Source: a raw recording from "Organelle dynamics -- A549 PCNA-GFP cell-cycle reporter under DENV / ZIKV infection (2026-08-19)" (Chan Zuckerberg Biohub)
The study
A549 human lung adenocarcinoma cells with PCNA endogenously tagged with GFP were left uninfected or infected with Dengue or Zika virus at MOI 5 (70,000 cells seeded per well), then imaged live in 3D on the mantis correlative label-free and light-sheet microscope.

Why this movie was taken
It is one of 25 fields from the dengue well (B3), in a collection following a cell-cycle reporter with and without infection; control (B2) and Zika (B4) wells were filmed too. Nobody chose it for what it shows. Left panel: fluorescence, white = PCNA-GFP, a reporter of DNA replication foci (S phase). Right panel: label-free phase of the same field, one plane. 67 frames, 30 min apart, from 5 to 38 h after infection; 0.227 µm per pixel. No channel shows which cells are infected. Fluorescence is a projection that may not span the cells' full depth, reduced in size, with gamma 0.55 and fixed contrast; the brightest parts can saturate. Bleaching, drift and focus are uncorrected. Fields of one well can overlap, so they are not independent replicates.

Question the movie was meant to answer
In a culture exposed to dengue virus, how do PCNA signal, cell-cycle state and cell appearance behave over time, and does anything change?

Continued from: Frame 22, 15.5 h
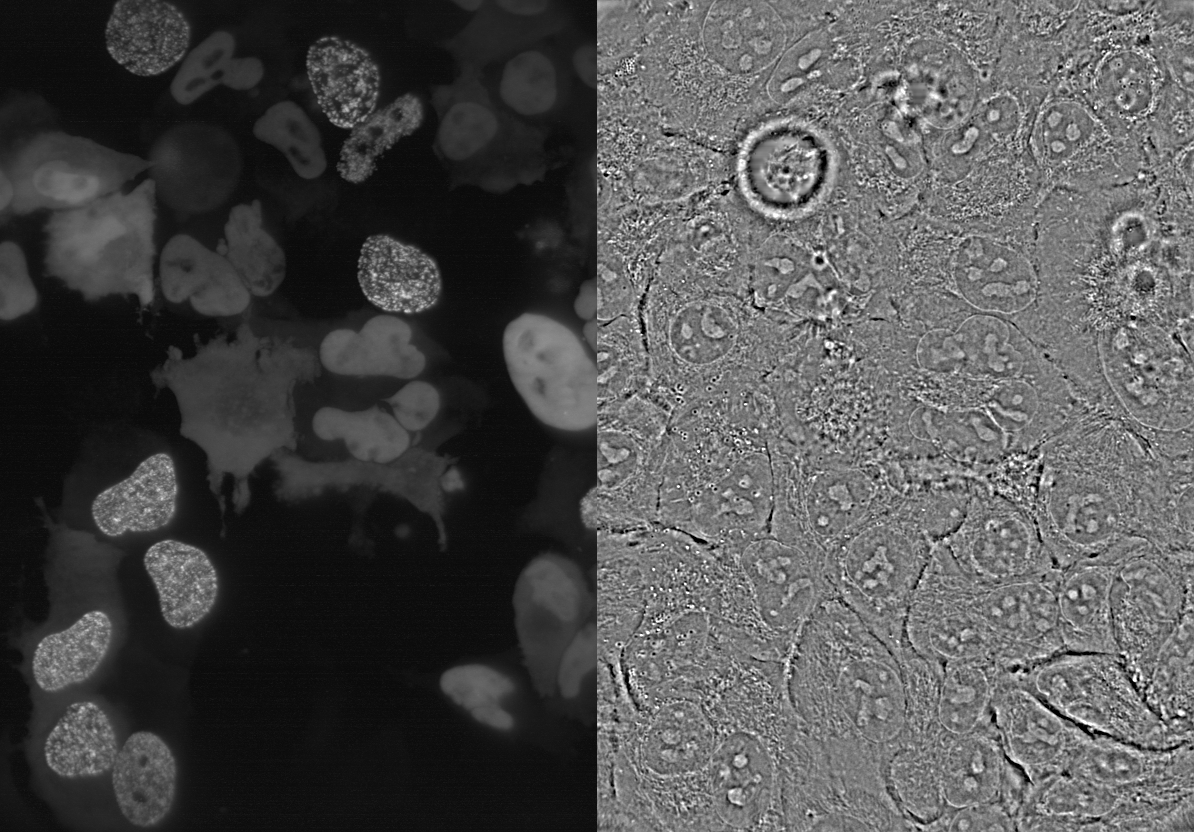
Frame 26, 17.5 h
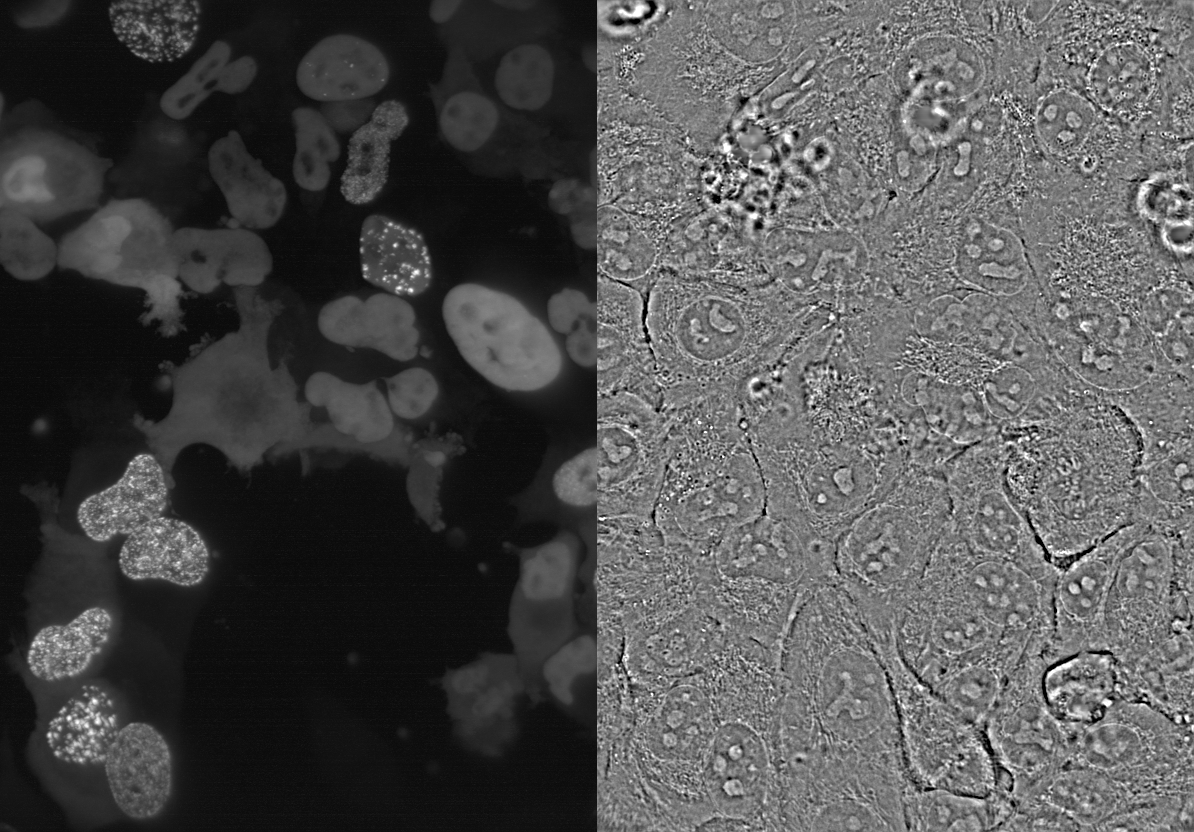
Replication is moving into its last stage in several cells, and again the slow phase is the coarsening while the finish is fast. The top-centre nucleus gathers PCNA into fewer clumps up to 17.0 h, then holds only specks on a diffuse background by 17.5 h, so it is entering G2. The central nucleus trails it, with large foci mostly at its rim and around nucleoli, as in late S. The elongated nucleus is far behind: 3 h after it entered S, its first coarse patches have given way to finer foci, as early S moves on.

The lower-right cell rounds and disperses PCNA by 16.5 h, a G2 of about 3.5 h, but becomes irregular without clear daughters. The large right-hand nucleus stays smooth, possibly in prolonged G2.

The vesiculated sphere breaks into fragments and loses PCNA, which confirms death. The suspected cytoplasts still lack nuclei. However, the lower left-edge cell only now concentrates PCNA in a nucleus, so delayed import cannot be dismissed there.

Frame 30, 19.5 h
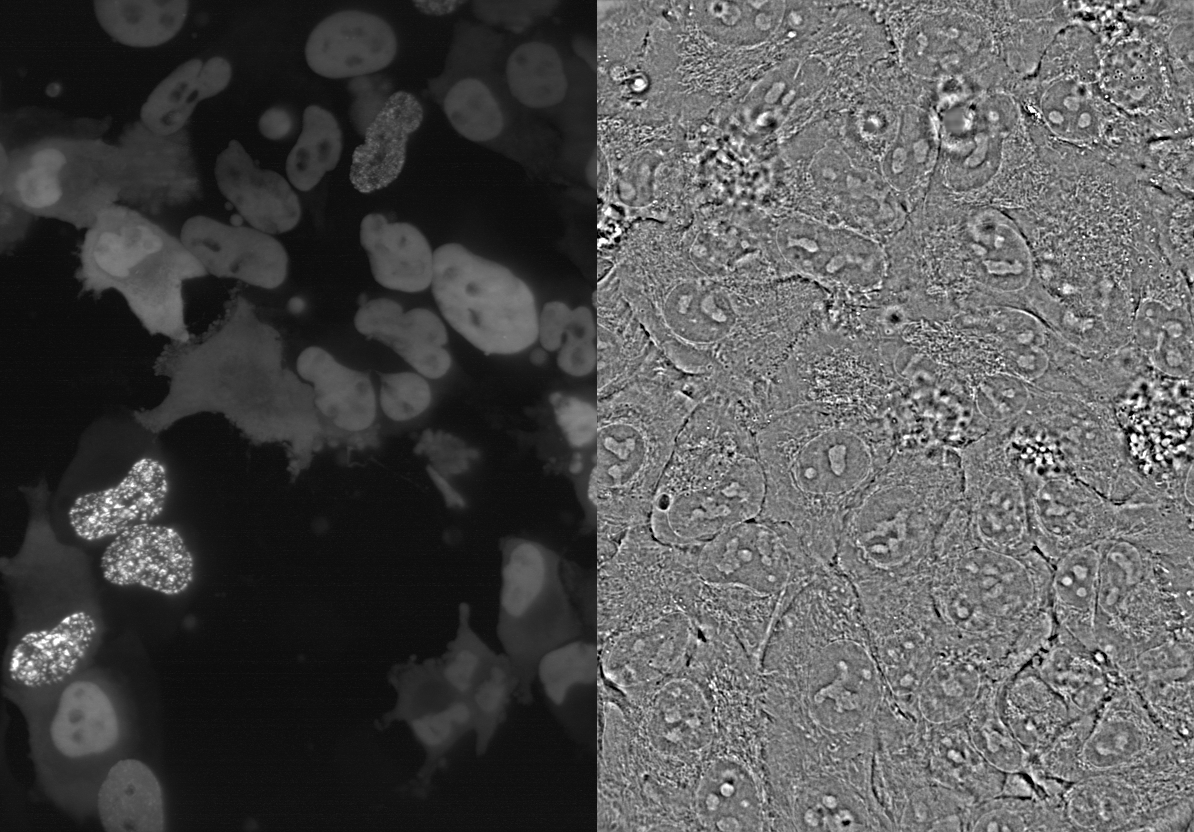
Three more cells finish replication and enter G2, so S-phase exit is still working, and again the final step is quick. The central nucleus sheds almost all its large foci between 17.5 and 18.0 h. A lower-left nucleus drops to a few clumps at 18.0 h and is diffuse by 18.5 h, and the upper-left nucleus at the top edge follows by 19.5 h. The other three lower-left nuclei coarsen their foci more slowly, so they are moving deeper into S.

The lower-right cell respreads with PCNA re-imported into at least two nuclear bodies, another mitotic exit with probably failed or uneven division, though overlapping daughters remain possible. The large right-hand nucleus has stayed diffuse for about 6.5 h, strengthening prolonged G2.

A speckled right-edge nucleus collapses by 19.5 h, after its surroundings turned granular at 19.0 h, probably death. The suspected anucleate strip breaks up amid granules, whereas the large one persists without a nucleus, making delayed import less likely. No marker ties either outcome to dengue.

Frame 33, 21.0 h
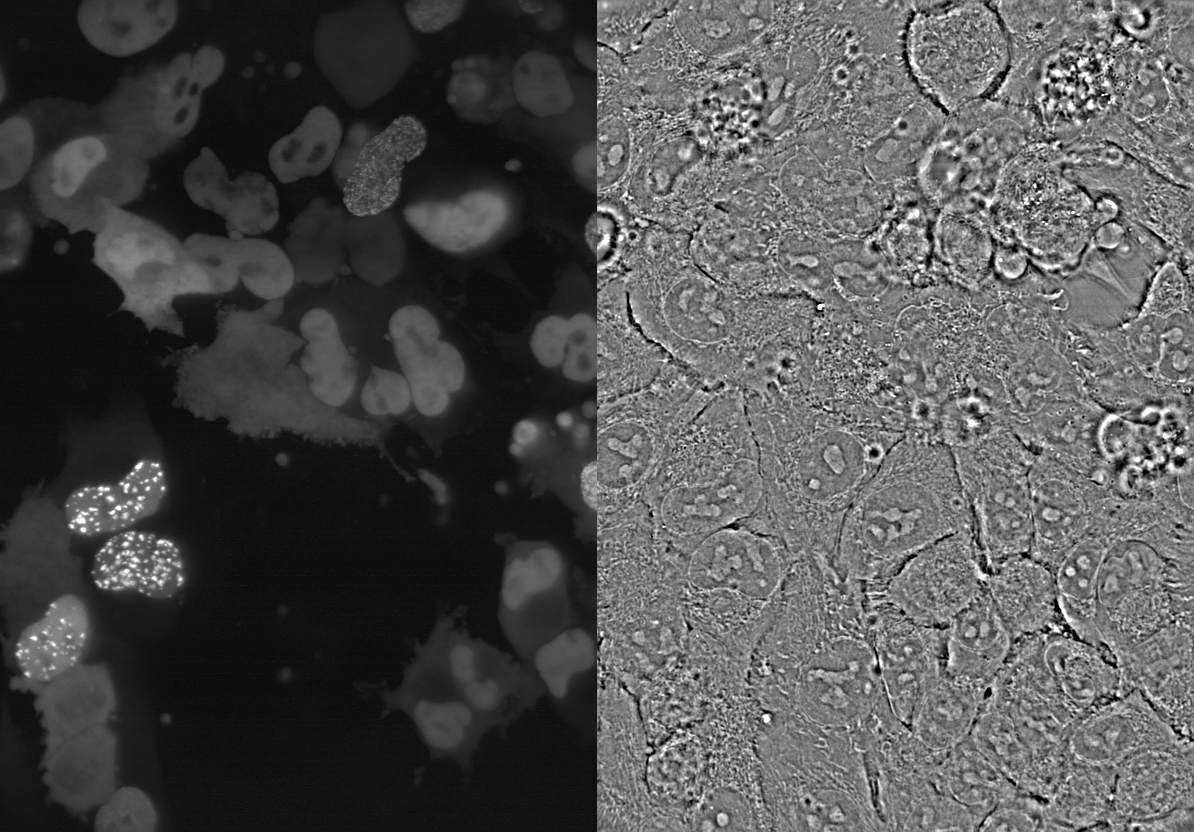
Division and death now run side by side: some G2 cells divide, whereas others fail. The central cell, which left S at 18.0 h, rounds and disperses its PCNA by 20.5 h and is two similar bodies by 21.0 h. The lower-left cell, in G2 since 18.5 h, rounds by 20.0 h and is paired by 20.5 h. Both look more even than the earlier central divisions, though nuclei have yet to reappear clearly. A top-edge cell has just rounded with dispersed PCNA, so it too has entered mitosis.

The large right-hand nucleus, diffuse for over 7 h, shrinks abruptly by 21.0 h as its cell retracts and blebs. PCNA stays concentrated, so probable death after a long G2 fits better than normal mitosis. An upper-right smooth nucleus collapses amid granules by 20.5 h, and the right-edge dying cell breaks into PCNA-filled spheres, supporting apoptosis.

The three lower-left S-phase nuclei thin to fewer foci, the lowest nearly finished. Deaths are accumulating, but dengue's role needs the control well.

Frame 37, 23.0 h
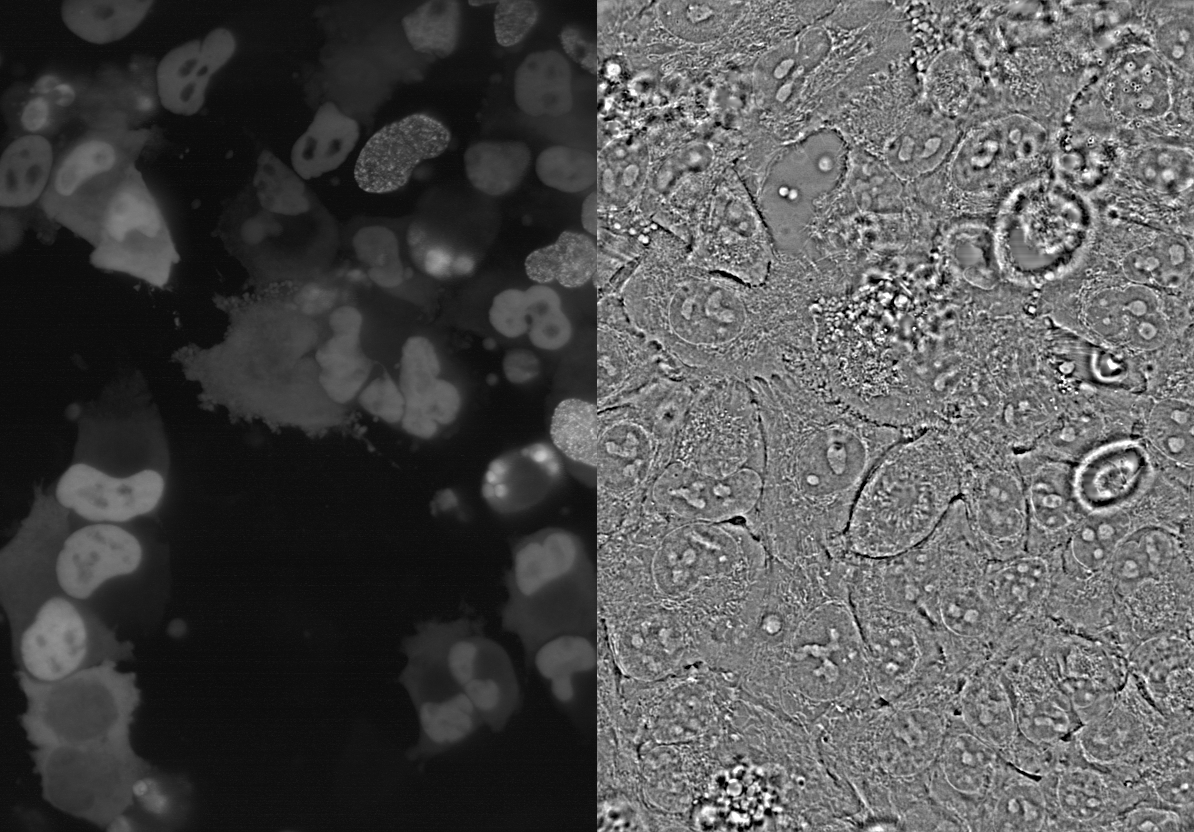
Replication ends abruptly in the three lower-left nuclei while death spreads among their neighbours. The nuclei lose nearly all PCNA foci between 21.0 and 21.5 h and are diffuse by 22.0 h, so they have probably entered G2. Their close timing could reflect shared ancestry.

The central division is now confirmed: both spreading daughters regain PCNA-filled nuclei by 22.0 h. The lower-left pair, divided by 20.5 h, instead has nuclei darker than its cytoplasm at 23.0 h, so PCNA import there is delayed or failing. The top-edge mitotic cell stays round until 22.0 h, then becomes irregular without clear daughters.

The long-G2 right-hand cell breaks into bright PCNA-filled bodies, which confirms death. A smooth nucleus above the large cytoplast compacts by 22.5 h and gives way to granular fragments; a bottom-edge cell also fragments. A lobed nucleus above loses PCNA by 22.5 h, leaving a smooth area in label-free, perhaps membrane rupture rather than apoptosis. Dengue's role remains unproven.

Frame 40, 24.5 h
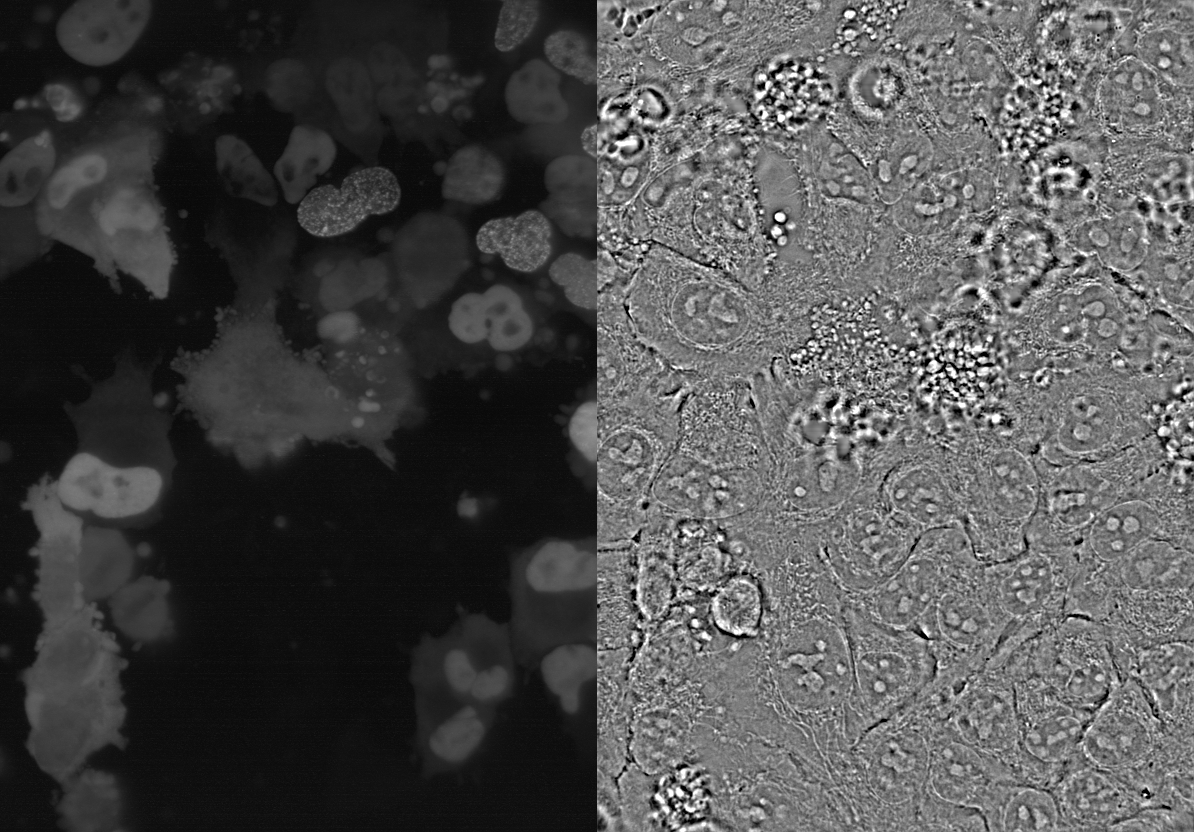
The central multinucleate cell dies about 12 h after its abnormal mitosis. Its PCNA-filled lobes break into a cluster of beads by 23.5 h, then into scattered bodies amid label-free granules, as in apoptosis. The neighbouring large cytoplast survives, still without a nucleus. An upper-left cell with a smooth nucleus collapses and fragments by 24.0 h, so death is not confined to failed divisions. In an earlier dying cell to the right, the bright PCNA bodies fade into a dim sphere by 24.0 h, probably through late membrane rupture.

Cycling continues. Of the three lower-left nuclei that left S near 21.5 h, the lowest disperses its PCNA by 23.5 h and the middle one by 24.0 h, again about 2 h of G2. The middle cell then forms two dim bodies, probably dividing, whereas the lowest becomes irregular, without clear daughters. The third stays in G2, so their timing is diverging. Several upper nuclei keep S-phase foci. One is the elongated nucleus, now dumbbell-shaped, which is 10 h into S and still carries fine foci with no late-stage clumps. No dengue-wide arrest is evident.

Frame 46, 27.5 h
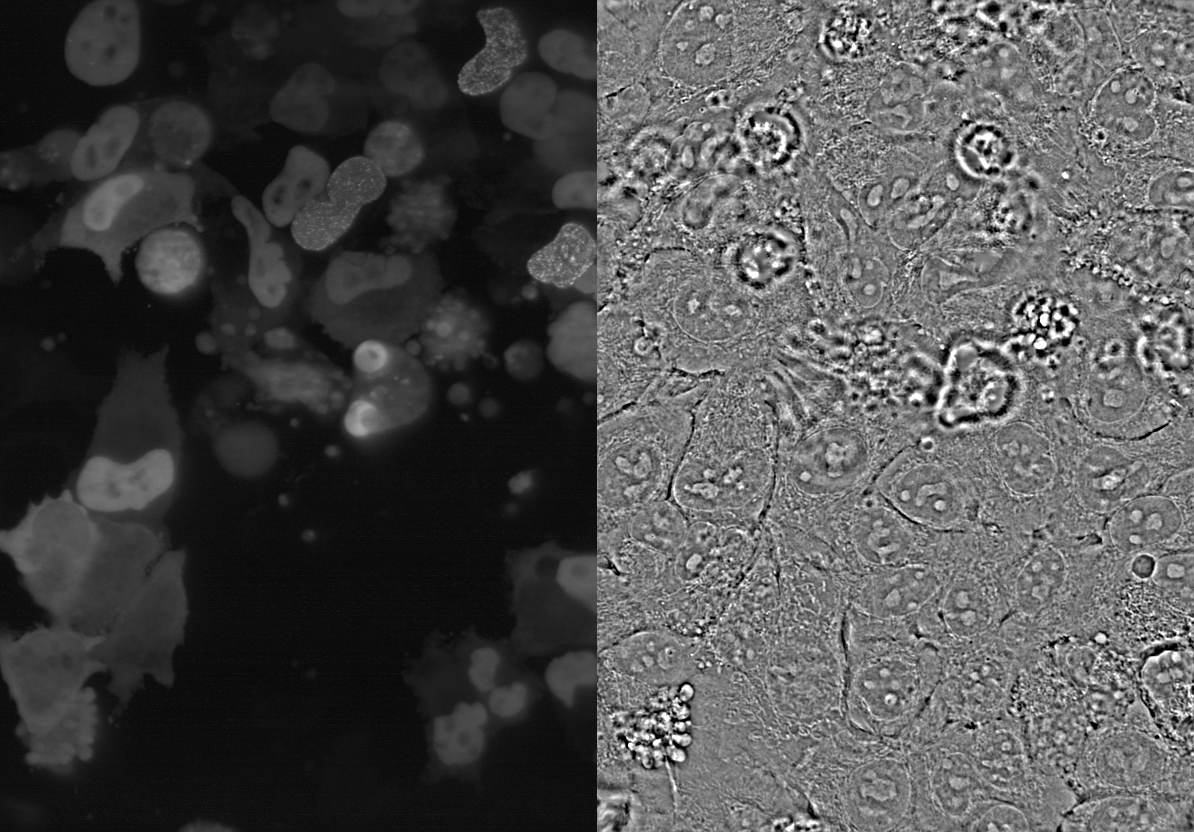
Death now outpaces division, and it reaches cells at several different points. The large central cytoplast retracts by 25.5 h, is a beaded, blebbing mass by 26.0 h and then shrinks away, having apparently never rebuilt a nucleus. Caspases act in the cytoplasm and need no nucleus, so apoptosis is plausible. The adjacent multinucleate remnant gathers its PCNA into two compact bodies.

The lobed nucleus to the right stays smooth until 25.5 h, then shrinks by 26.0 h and is beaded by 26.5 h; a dim nucleus nearby fragments from 25.0 h. The lower left-edge daughter, slow to import PCNA, collapses at 25.0 h and rounds, while its sister keeps a nucleus. A lower-left cell turns beaded between 27.0 and 27.5 h, and its neighbours spread with PCNA still outside clear nuclei.

Replication persists, though not always at a normal pace: the right-hand S-phase nucleus has coarser foci, whereas the dumbbell-shaped one is still fine 13 h after it entered S. The third lower-left nucleus remains in probable G2 after 6 h. Uninfected fields filmed in parallel show few dying cells at this age, so the timing fits late viral stress. Those fields began sparser, however, and no marker shows infection, so the cause stays open.

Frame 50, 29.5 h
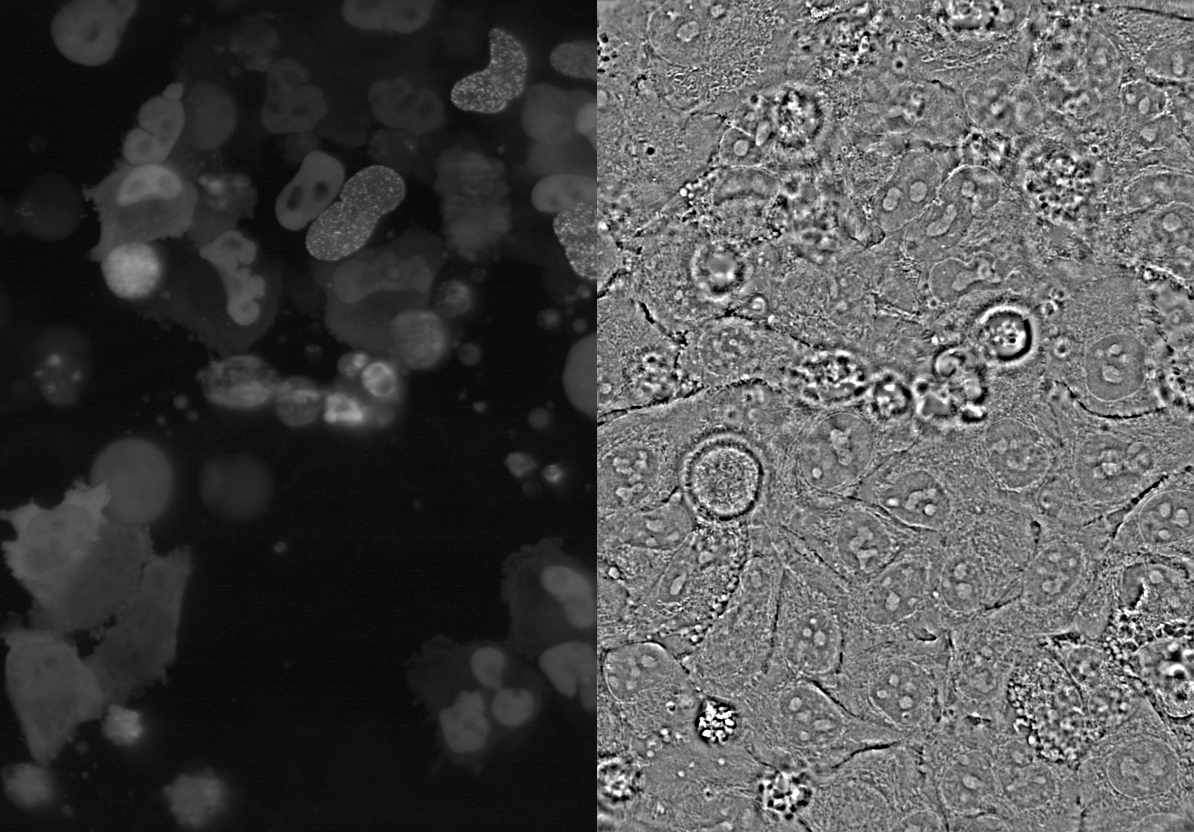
The third lower-left cell finally enters mitosis, so its long G2 was a delay rather than a permanent arrest. Its PCNA stays nuclear through 28.5 h, then fills a rounded cell by 29.0 h as the envelope breaks down. That puts G2 at about 7 h, against roughly 2 h in its two neighbours. A PCNA-negative cell near the bottom aligns what looks like a metaphase plate at 28.0 h and has probably divided by 28.5 h, so normal mitosis also persists.

Death is mostly advancing in cells already committed. The beaded cell right of centre becomes a smooth sphere by 28.0 h, still holding PCNA, so its membrane is probably not fully open. The lower-left beaded mass comes apart from a spread cell that survives, suggesting they were separate cells. The central elongated nucleus becomes lobed from 28.5 h, perhaps an early sign of stress. The dumbbell-shaped nucleus has more distinct foci but no large clumps 15 h into S, so its replication continues slowly. The multinucleate lower-right cell keeps its nuclei, although its cytoplasm is coarsely granular.

